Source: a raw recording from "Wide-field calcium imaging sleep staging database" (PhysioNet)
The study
A collection of wide-field GCaMP recordings from 12 mice at 16.81 Hz, with each 10 s epoch scored by the authors as wake, NREM sleep, REM sleep or artefact.

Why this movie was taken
It is one recording of many in a sleep-staging collection, not picked for what it shows, and may be uneventful. This minute of mouse Ms7 was excerpted to hold a change of scored state if there was one: NREM for the first three 10 s epochs (0-30 s), REM for the last three (30-60 s). No stimulus is mentioned. It is a single view of the whole dorsal cortex, front apparently up; single cells are not resolved. Grey level reports the GCaMP calcium signal as processed by the authors: mid-grey baseline, white +3.2%, black -3.2%, black outside the brain. Contrast is fixed throughout but set separately for each movie. The whole-brain mean appears to have been removed, so shared slow waves are hidden and regions can look opposed. There are 504 frames over 60 s, each the mean of 2, enlarged 4-fold. Spatial scale, exact genotype and labelled cell type are not given.

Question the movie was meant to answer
How, if at all, does the pattern of calcium signal across the cortex differ between epochs scored as different states?

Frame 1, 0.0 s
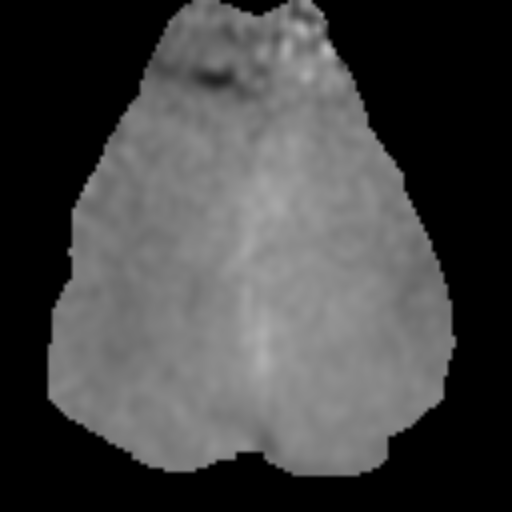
The dorsal cortex of both hemispheres is in view, from frontal and motor areas through somatosensory cortex to retrosplenial cortex at the midline and visual cortex at the back. GCaMP brightens when calcium enters active cells, so each point sums the spiking and synaptic activity of many cells, blurred by the indicator's slow kinetics. In other work, cortical neurons in NREM alternate between depolarised, firing up states and silent down states, and thalamocortical loops spread these as slow waves. In REM, cholinergic drive largely replaces that rhythm, and activity becomes more region-specific. The recording asks whether the cortical pattern shifts when the scored state goes from NREM to REM.

This first epoch is scored NREM, and the cortex shows little regional contrast: most of both hemispheres lies near baseline, with a weak relative elevation along the midline and slightly lower lateral cortex. That does not mean the cortex is quiet, because a slow wave shared by all areas would be removed with the whole-brain mean. The strongest contrast is at the frontal edge, a sharp dark band on one side and fine bright speckle on the other. Its narrow, one-sided form suggests a vessel, blood-volume change or low signal at the edge rather than neural activity, though one frame cannot settle this.

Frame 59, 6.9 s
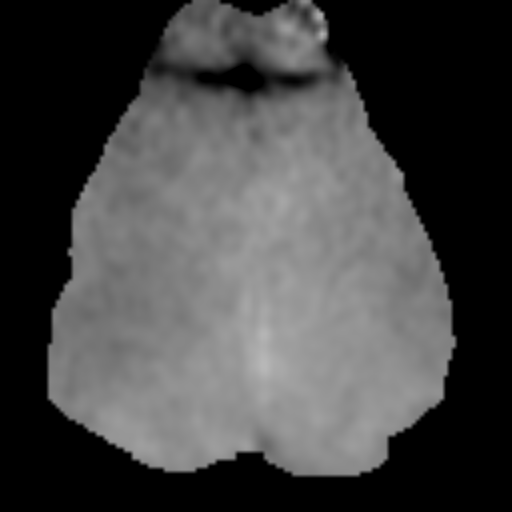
The sharpest change is probably vascular or mechanical rather than cortical firing. The dark band lies mainly on one side, crosses weakly at 1-2 s, then by 6.9 s deepens and spans both hemispheres, widest at the midline. That layout resembles the large veins between the olfactory bulbs and frontal cortex, where they meet the sagittal sinus, so the tissue in front is probably olfactory bulb. More blood there would absorb more light, if the haemodynamic correction is incomplete. In other work, arterioles oscillate slowly and strongly in NREM, but venules did not show those state-linked changes (PMC9941497), so a small shift of the brain is an equally good explanation.

Across the cortex itself, contrast stays low but a pattern is building. Posterior, probably visual, cortex rises in both hemispheres by about 0.3% and parasagittal retrosplenial cortex stays about 0.4% above the mean, while lateral cortex of one hemisphere stays slightly low. Posterior neurons may be relatively more active. The midline elevation strengthens over the first few seconds, then fades anteriorly by 6.9 s; its narrow posterior streak may be sinus signal, so it cannot be read simply as retrosplenial activity.

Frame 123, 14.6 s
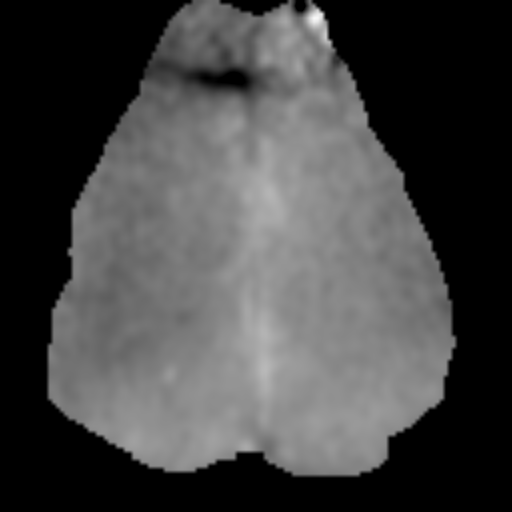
Posterior cortex is now the broad area standing above the rest within NREM. Probably visual cortex on both sides reaches about 0.5% by 9.0 s and stays there at 14.6 s, with parasagittal retrosplenial cortex nearly as high, while lateral, probably somatosensory, cortex of one hemisphere returns to baseline near 10 s and then sinks to about -0.3%. Posterior neurons may be relatively more active; in other work, mouse NREM swings between an occipital, REM-like pattern and its opposite (PMC9653484). With the mean removed, the olfactory bulb region's darkening pushes all cortex up a little (about 0.1-0.2%), which is too small to explain the full posterior rise. A medial frontal patch dims near 9-10 s and recovers by 12.0 s to its earlier level, so it is a fluctuation. The posterior midline streak stays steady.

The dark band at the olfactory bulb border shrinks by 8.2 s, spreads across the midline again at 9.4-10.7 s, then withdraws to one side. The spread at 6.9 s was therefore one swing of a fluctuation, not a lasting change. A faint dark line running back along the midline at 14.6 s fits the sagittal sinus, supporting a vascular location. Reversal within about a second is quick for venous filling, so slight brain movement probably contributes.

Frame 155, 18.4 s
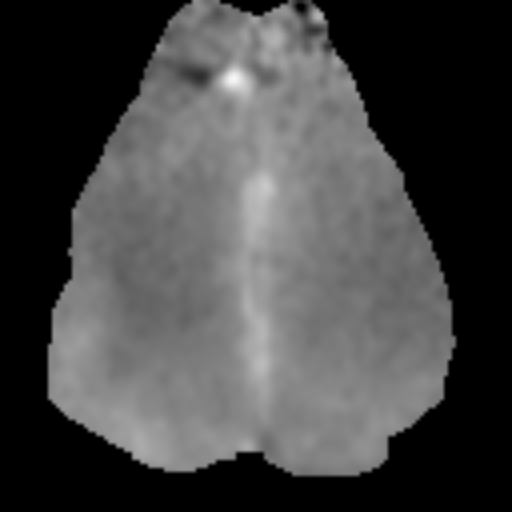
Lateral, probably somatosensory, cortex sinks together in both hemispheres here, still within NREM, as the veins at the olfactory bulb border reverse. From 16.5 to 18.4 s it falls from about baseline to -0.45% on both sides, and parasagittal retrosplenial cortex falls with it, while posterior, probably visual, cortex stays about 0.3% up. Over the last 1.3 s the dark band, which had sent a wedge back along the sagittal sinus, withdraws and its midline junction flips to bright. The neurons may be entering a relatively quieter spell, but with the mean removed the fall is only relative, and its pairing with the veins keeps blood volume, imperfect correction or slight brain movement as shared causes. Two rounded lobes in front of the band at 15.9 s support their identity as olfactory bulbs.

The midline streak sharpens at the same time, but its retrosplenial part barely changes. It stands out mainly because the cortex beside it falls, and only its motor-level part truly strengthens, from about 0.9 to 1.4%, as the medial frontal patch narrows onto the midline. The far posterolateral edge of one hemisphere brightens briefly, peaking near 17.8 s.

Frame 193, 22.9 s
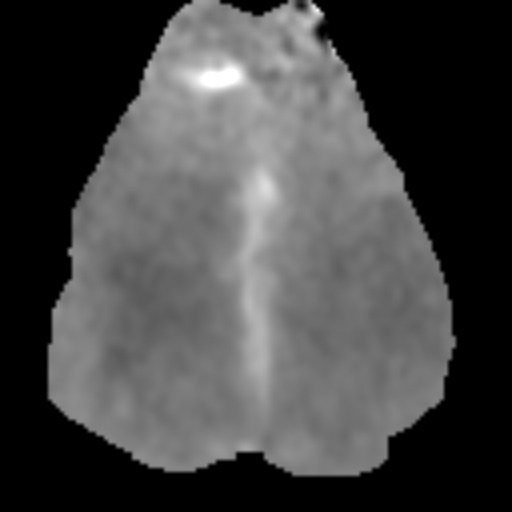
Medial and lateral cortex swing in opposition and back within this NREM stretch, in step with the veins at the olfactory bulb border. The border turns strongly bright by 19.1 s, mainly on one side, as lateral, probably somatosensory, cortex bottoms near -0.6%. It dims, flickers bright again near 21.0 s, then is dark at 21.8-22.6 s as lateral cortex recovers to about -0.1%. The streak's motor part dips near 22.0 s while its retrosplenial part holds.

Then the whole field flips. At 22.5-22.6 s cortex beside the retrosplenial midline brightens for two frames (to about +0.6%) as the posterior edge drops; by 22.9 s the border and streak are bright and lateral cortex is down to -0.6% on both sides. Whole-field jumps within one frame (0.12 s) are too fast for venous filling and hard to reconcile with slow GCaMP decay, so a brief brain movement probably takes part. A twitch or microarousal could cause one, but none is recorded here. Mean removal offers another reading: if cortical neurons fall silent together in an NREM down state, sinus tissue that does not take part would look bright by comparison. That could explain the streak, but probably not the much larger border swing. Posterior, probably visual, cortex, above the mean for most of the NREM so far, ends this interval about 0.25% below it.

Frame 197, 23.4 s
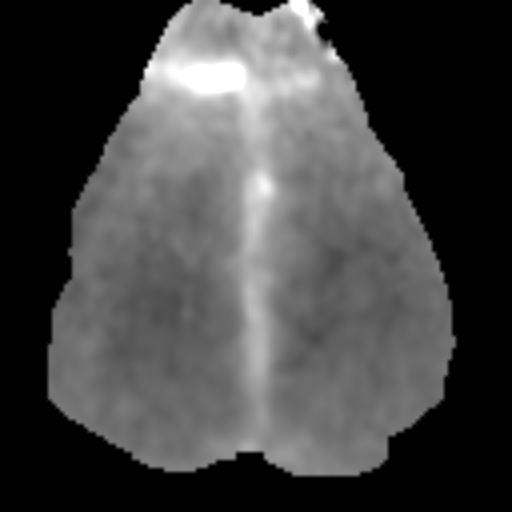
The superior sagittal sinus and the veins at the olfactory bulb border now probably change as one connected drainage system, still within NREM. Over half a second the border signal grows steadily, spreading outward on one side and more weakly across to the other. The midline streak extends forward through frontal cortex to meet it by 23.3-23.4 s. The resulting T shape matches the venous confluence better than any cortical area, so the anterior midline part is unlikely to be mainly medial motor activity.

The cortex divides front from back at the same moment. Lateral parietal cortex sinks to about -0.9% on both sides, parasagittal retrosplenial cortex to -0.6% and posterior, probably visual, cortex to -0.5%, while frontal cortex rises to about +0.4%. Neurons behind frontal cortex may share a brief quiet spell, but so synchronous a change with the veins also fits blood volume or movement. Faint dark lines beside the midline of one hemisphere are perhaps surface vessels; if so, vessels are changing in opposite directions, which a uniform fall in blood volume would not explain. The bright spot on the anterior midline holds its place, arguing against a large brain shift but not a small one.

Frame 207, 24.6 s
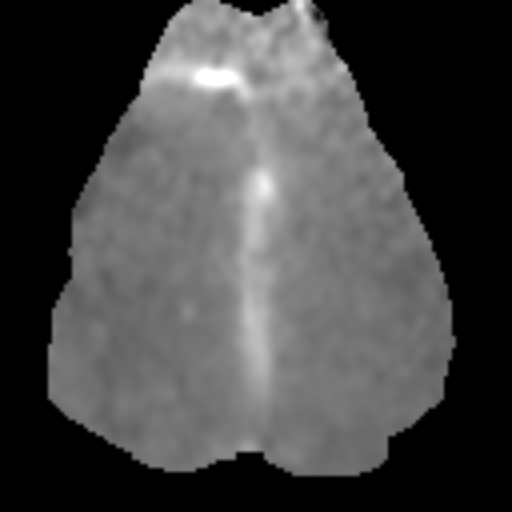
The drainage system at the front of the brain relaxes over about a second, while lateral cortex returns part of the way toward baseline, still within NREM. The signal in the veins at the olfactory bulb border is broadest at 23.6 s, then shrinks steadily to a short segment on one side. Its weaker branch across the midline fades, and so does the frontal stretch of the sagittal sinus. This gradual decline suits blood volume refilling the veins better than the earlier abrupt flips did, though brain movement settling back is also possible.

Lateral, probably somatosensory, cortex recovers in both hemispheres from about -0.9 to -0.4%, and the faint dark lines beside the midline disappear, as transient vessel changes would. Posterior, probably visual, cortex does not follow until the end, staying near -0.5% to 24.3 s, so the posterior areas do not simply mirror the lateral ones. The midline streak from motor to retrosplenial cortex persists throughout. A shared down state exposed by mean removal should have faded with the lateral darkening, so that reading of the streak is now weaker; sinus signal or sustained medial activity remains possible.

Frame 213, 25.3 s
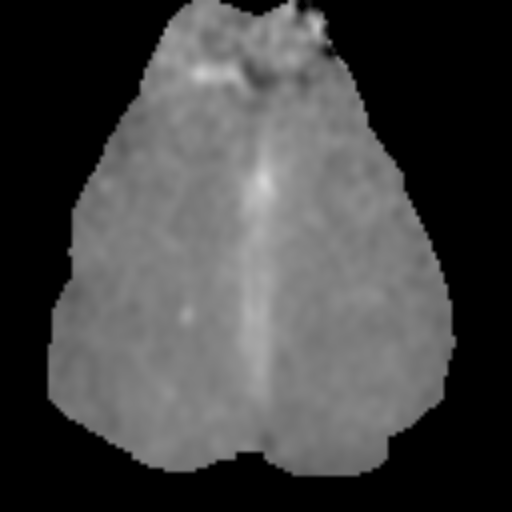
The venous drainage at the front of the brain keeps relaxing and its midline part now passes below baseline, still within NREM. The bright segment at the olfactory bulb border fades gradually over 0.7 s, while the midline junction beside it darkens from 24.7 s and the darkening reaches weakly into the other side by 25.3 s. Blood refilling the confluence first would fit, because more blood absorbs more light. However, bright and dark lying side by side along one vessel edge is also what a slight sideways or forward shift of the brain would produce, so the two cannot be separated here.

The midline streak dims and softens from motor to retrosplenial cortex, following the border's decline. This favours a shared vascular or movement driver over sustained medial firing, though neurons beside the midline may still contribute. Lateral cortex is now nearly even in both hemispheres, with no sign yet of a regional pattern that would mark a change of state.

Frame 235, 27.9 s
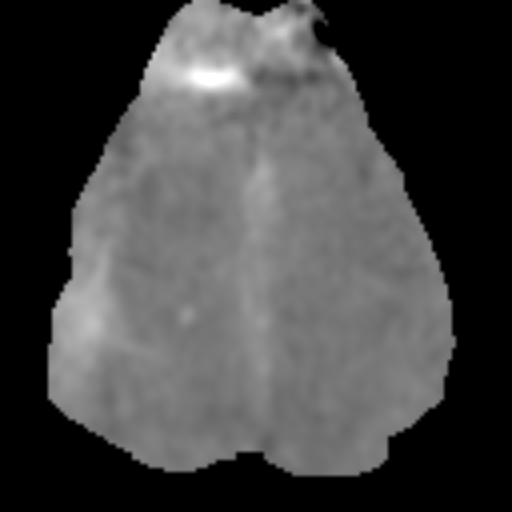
One hemisphere now changes on its own, shortly before the scored switch to REM. The veins at the olfactory bulb border darken around the midline by 26.1 s, then that hemisphere's side turns strongly bright from 26.6 s and stays so to 27.9 s, while the other side remains dark. Over the same seconds its posterolateral edge, probably auditory or temporal cortex, climbs steadily from about -0.4 to +1%, with a thin oblique line running toward the midline.

That branching outline looks more like a surface vessel than a cortical area, so imperfectly corrected blood volume, or a slight tilt of the brain, is likelier than local firing. Raised activity in lateral neurons remains possible, but a global sleep-state change should probably involve both hemispheres. The same edge also brightened briefly near 11 and 18 s, well inside NREM, so this is probably a recurring local swing rather than a sign of the coming transition. Its direction is also wrong for the rise in blood volume known to precede and accompany REM in mice (PMC13408869), which dims fluorescence.

The midline streak fades while the border brightens, so the earlier idea that one driver moves both together is weakened. Posterior, probably visual, cortex begins to sink on both sides from about 26.5 s.

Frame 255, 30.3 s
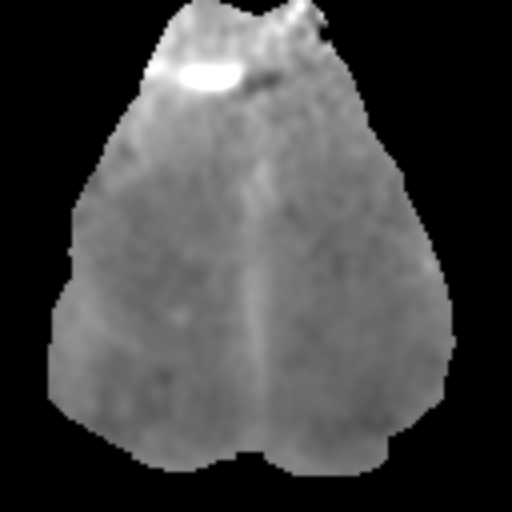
Across the scored NREM-to-REM boundary, the cortex divides front from back, as it did briefly at 23.4 s, but now more slowly. Posterior, probably visual, cortex sinks on both sides from about -0.3 to -0.6% and parietal and parasagittal retrosplenial cortex to about -0.4%, while frontal cortex rises from about 28.5-29 s, most clearly in the hemisphere with the bright border veins. The posterior fall comes before the frontal rise, and both start before 30 s, which is plausible because 10 s scoring cannot place the transition exactly.

Posterior neurons may be relatively less active, but this is the reverse of the occipital and retrosplenial activation reported to build up before REM in mice (PMC9653484). Blood is another candidate: cortical blood volume rises before REM starting in posterior and retrosplenial cortex, and blood attenuates fluorescence (PMC13408869), so incomplete correction would dim posterior cortex first. The border signal grows to saturation and reaches the lateral edge over the same seconds, so movement or spillover into frontal cortex is also possible, and mean removal lowers the rest by about 0.1-0.2% in return.

The posterolateral patch peaks near 28.6 s at about 1.2% and then fades. The midline streak strengthens until about 29.1 s, then softens anteriorly while the border stays bright, so the two are only loosely coupled.

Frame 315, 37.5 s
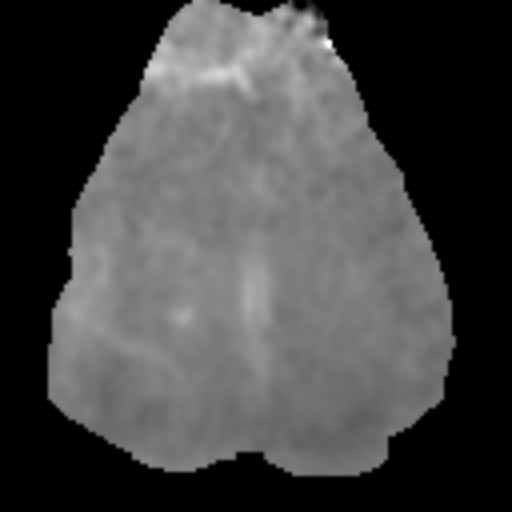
Early in scored REM, parietal cortex recovers but posterior cortex does not. The front-to-back gradient is steepest near 31.5 s, when frontal cortex sits about 0.9% above posterior, probably visual, cortex. By about 34 s parietal and lateral cortex are close to baseline on both sides and frontal cortex has lost most of its rise, yet the posterior edge stays 0.45-0.7% below the mean to 37.5 s, lower in one hemisphere. Half of the gradient therefore persists into REM, carried by the posterior cortex. Neurons there may be relatively less active, contrary to the occipital activation reported for mouse REM (PMC9653484); extra posterior blood, incompletely corrected, would look the same. Mean removal could also hide a shared increase.

Border vein signal on one side stays near saturation until about 36.5 s, outlasting the parietal dip, which weakens simple spillover, although saturation hides its true size. It then collapses to a thin line by 37.5 s, as a blood-volume change or brain movement might cause.

The midline streak breaks into a motor-level patch and a retrosplenial-level segment; the front patch fades by 37.5 s. Retrosplenial neurons may contribute to the remainder, but it does not strengthen. A thin oblique line in one posterolateral hemisphere is probably a surface vessel.

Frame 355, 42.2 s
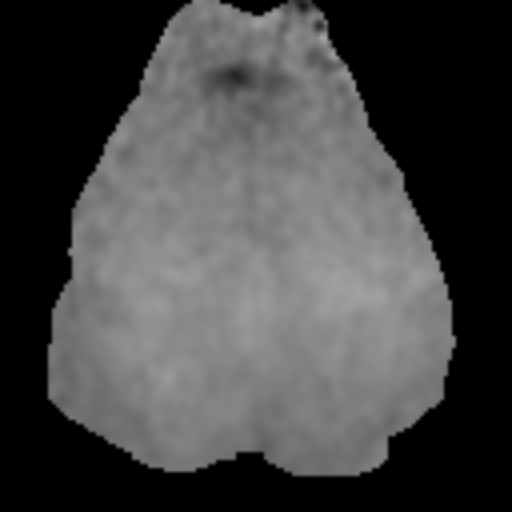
Scored REM now includes an abrupt swap between the midline and the broad cortical surface. The border veins first flicker between bright and dark at 38-39.6 s, too fast for venous filling alone. The midline streak rebuilds from about 38.5 s and by 39.2-39.8 s runs the full length of the brain, joining the border veins of the hemisphere opposite the earlier bright one, while parietal and retrosplenial-flanking cortex dips to about -0.4% and posterior, probably visual, cortex to -0.7%. That vessel-like path again suggests the sagittal sinus and its tributary. Because it recurs in REM, where synchronous down states should be rarer, an NREM down state is a still weaker explanation.

The swing then reverses. The venous junction darkens from about 40.5 s, parietal, probably including posterior somatosensory, cortex crosses baseline in both hemispheres near 41.2 s and climbs steadily to about +0.3% at 42.2 s, and posterior cortex recovers to about -0.2%. The streak shortens by 41.4 s and is almost gone by 42.2 s, when the frontal midline is dark. Neurons across the posterior half may be gaining activity, but the venous change comes first by about half a second, so blood volume or movement remains a likely shared cause.

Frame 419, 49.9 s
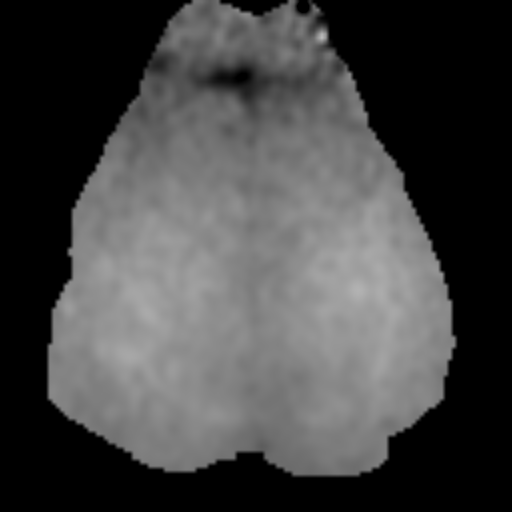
Scored REM now holds a sustained regional pattern: lateral parietal, probably posterior somatosensory, cortex sits above the midline and frontal cortex in both hemispheres. It reaches about 0.4% on both sides by 42.6 s, becomes lopsided at 44-45 s, is even again by 46.5 s and is strongest at 49.9 s, at about 0.6%, as frontal cortex sinks to -0.3%. Parasagittal retrosplenial and posterior, probably visual, cortex rise more modestly, to about 0.2 and 0.1% by 47.6 s. Neurons over much of the posterior half may be relatively more active, but the peak is lateral parietal. In other work mouse REM shows occipital activation with low somatosensory and motor activity (PMC9653484), so only part of this pattern fits. Fine branching lines within the raised areas suggest surface vessels contribute.

The sagittal midline falls to baseline posteriorly and below it at motor level from about 43 s, while the border veins stay dark and broaden. More blood there would fit the REM rise in blood volume known in mice (PMC7758068), though that rise builds over tens of seconds. Balancing the dark front end could lift the rest of the cortex by only about 0.1%, so it does not by itself make the parietal pattern. A one-sided posterolateral brightening peaks at 44.8 s and fades over the next 2-3 s, so it looks separate from the bilateral pattern.

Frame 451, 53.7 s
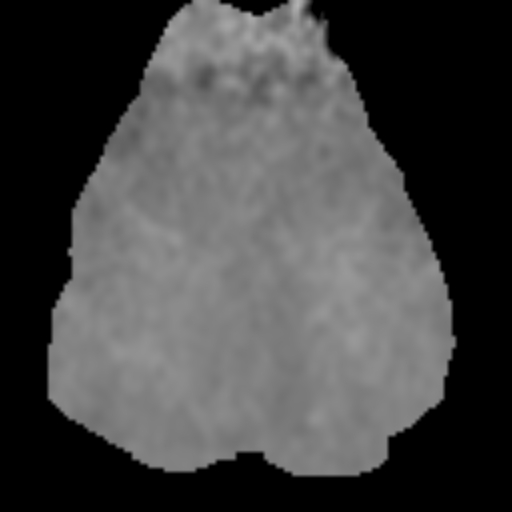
Within scored REM, the parietal pattern weakens in steps rather than holding steady. Lateral parietal, probably posterior somatosensory, cortex falls on both sides from about 0.6 to 0.4% between 50 and 51.2 s, holds near 0.45% until 52.5 s, then drops to about 0.25% by 53.7 s. It never returns to baseline here, so this is a stepped decline, not separate pulses. The two hemispheres move closely together, as neurons driven in common would, but a shared vascular cause would do the same. Brief phasic events are known in REM from other work, but no twitch or eye movement is recorded here to test for them.

The veins at the olfactory bulb border lose much of their darkness between 50.5 and 51.2 s and continue toward baseline by 53.7 s, in step with the parietal decline, which keeps sinus blood volume or movement as a shared explanation. Frontal cortex returns toward baseline too, so the whole front-to-back contrast is relaxing. Parasagittal retrosplenial and posterior, probably visual, cortex stays only about 0.1-0.2% above the mean and fades as well, so there is no separate occipital rise.

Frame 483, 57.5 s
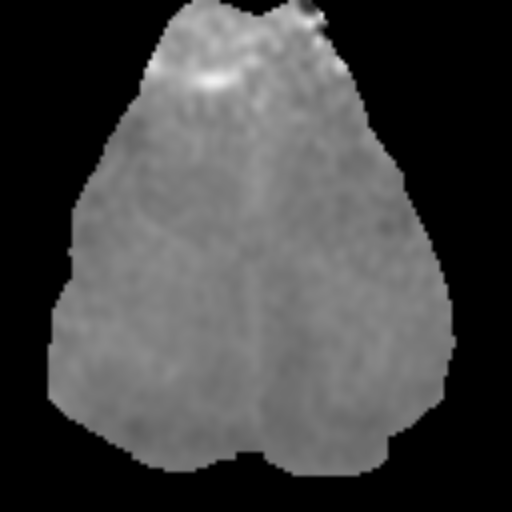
Parietal cortex holds a weak plateau and then loses it, still in scored REM. Lateral parietal, probably posterior somatosensory, cortex stays about 0.2% up on both sides from 54 to 56.9 s, with at most a slight swell to 0.27% near 56.4 s, and is nearly flat at 57.5 s. Bright signal in the border veins appears on one side at 54.3 s and grows to about 1.4% by 55.5 s without shifting the plateau, so a change confined to that side does not move parietal cortex. When the brightening reaches the midline junction and the other side from about 57 s, parietal cortex falls, as it did with the wider venous change at 39-40 s. Coordinated neurons in the two hemispheres remain possible, but the fall favours a shared driver such as blood volume, movement or mean removal.

The sagittal sinus region fits that reading: the posterior midline is slightly dark near 56.4 s, and a thin bright streak replaces it at 57.5 s. Darker tissue beside one flank of the streak could reflect a slight sideways brain shift. Because the streak occurs in both scored states, it does not mark NREM. Posterior, probably visual, cortex sinks to about -0.4% over the last second.

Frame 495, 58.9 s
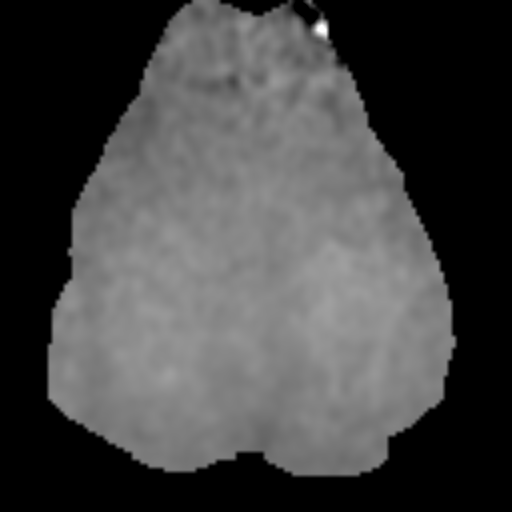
Posterior and parietal cortex rise together in scored REM, as part of a front-to-back gradient opposite to the one near 30 s. Lateral parietal, probably posterior somatosensory, cortex lifts from about 58.2 s and is about 0.35% up at 58.9 s, more in the hemisphere opposite the bright border veins. Parasagittal retrosplenial cortex gains as much, from about -0.2 to +0.15%, and posterior, probably visual, cortex recovers from -0.4 to nearly the mean, while frontal cortex and olfactory bulb darken. Posterior neurons may be relatively more active, which comes closer to the occipital shift reported for mouse REM (PMC9653484), although parietal cortex still leads and visual cortex only regains the mean.

The border veins brighten across both sides, strongest near 57.7-58.2 s, then fade to patchy darkness as the posterior half rises. The sinus streak is lost to view, mainly because the cortex beside it has risen to its level. This renewed coupling favours blood volume or movement as a shared driver. Mean removal could also lift posterior cortex as frontal signal falls, but that balance is worth only about 0.1%.

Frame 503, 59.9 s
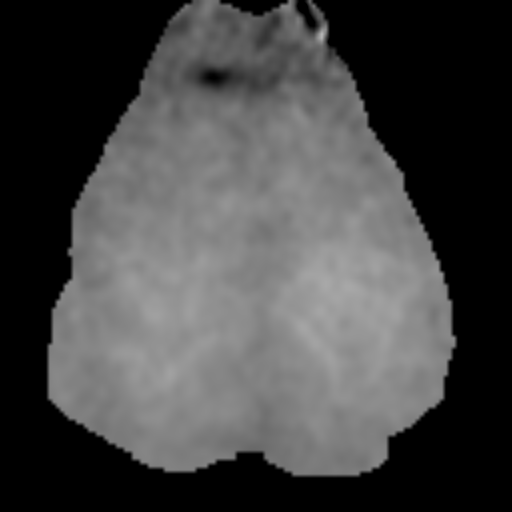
Scored REM ends with lateral parietal, probably posterior somatosensory, cortex raised on both sides and still rising. It goes from about 0.4% at 59.0 s to 0.5% by 59.4 s and holds there at 59.9 s, stronger in the hemisphere opposite the formerly bright border veins. Parasagittal retrosplenial cortex rises with it to about 0.3% and posterior, probably visual, cortex to just above the mean. Neurons across the posterior half may be gaining activity together, led by parietal cortex.

The border veins darken steeply over the same second, to about -1.7%, and the midline between the raised areas falls to near baseline. By 59.9 s fine oblique bright lines cross parietal cortex on both sides. These are probably surface vessels, so blood volume or movement contributes within the raised area itself.

Over the minute, bilateral parietal rises above the midline appear only in scored REM, and only after about 42 s, while the midline stays brighter than parietal cortex throughout NREM and the first 12 s of REM. With one transition, mean removal and parietal signal that runs opposite to the border veins in both states, this is a suggestive difference, not a demonstrated neural signature.

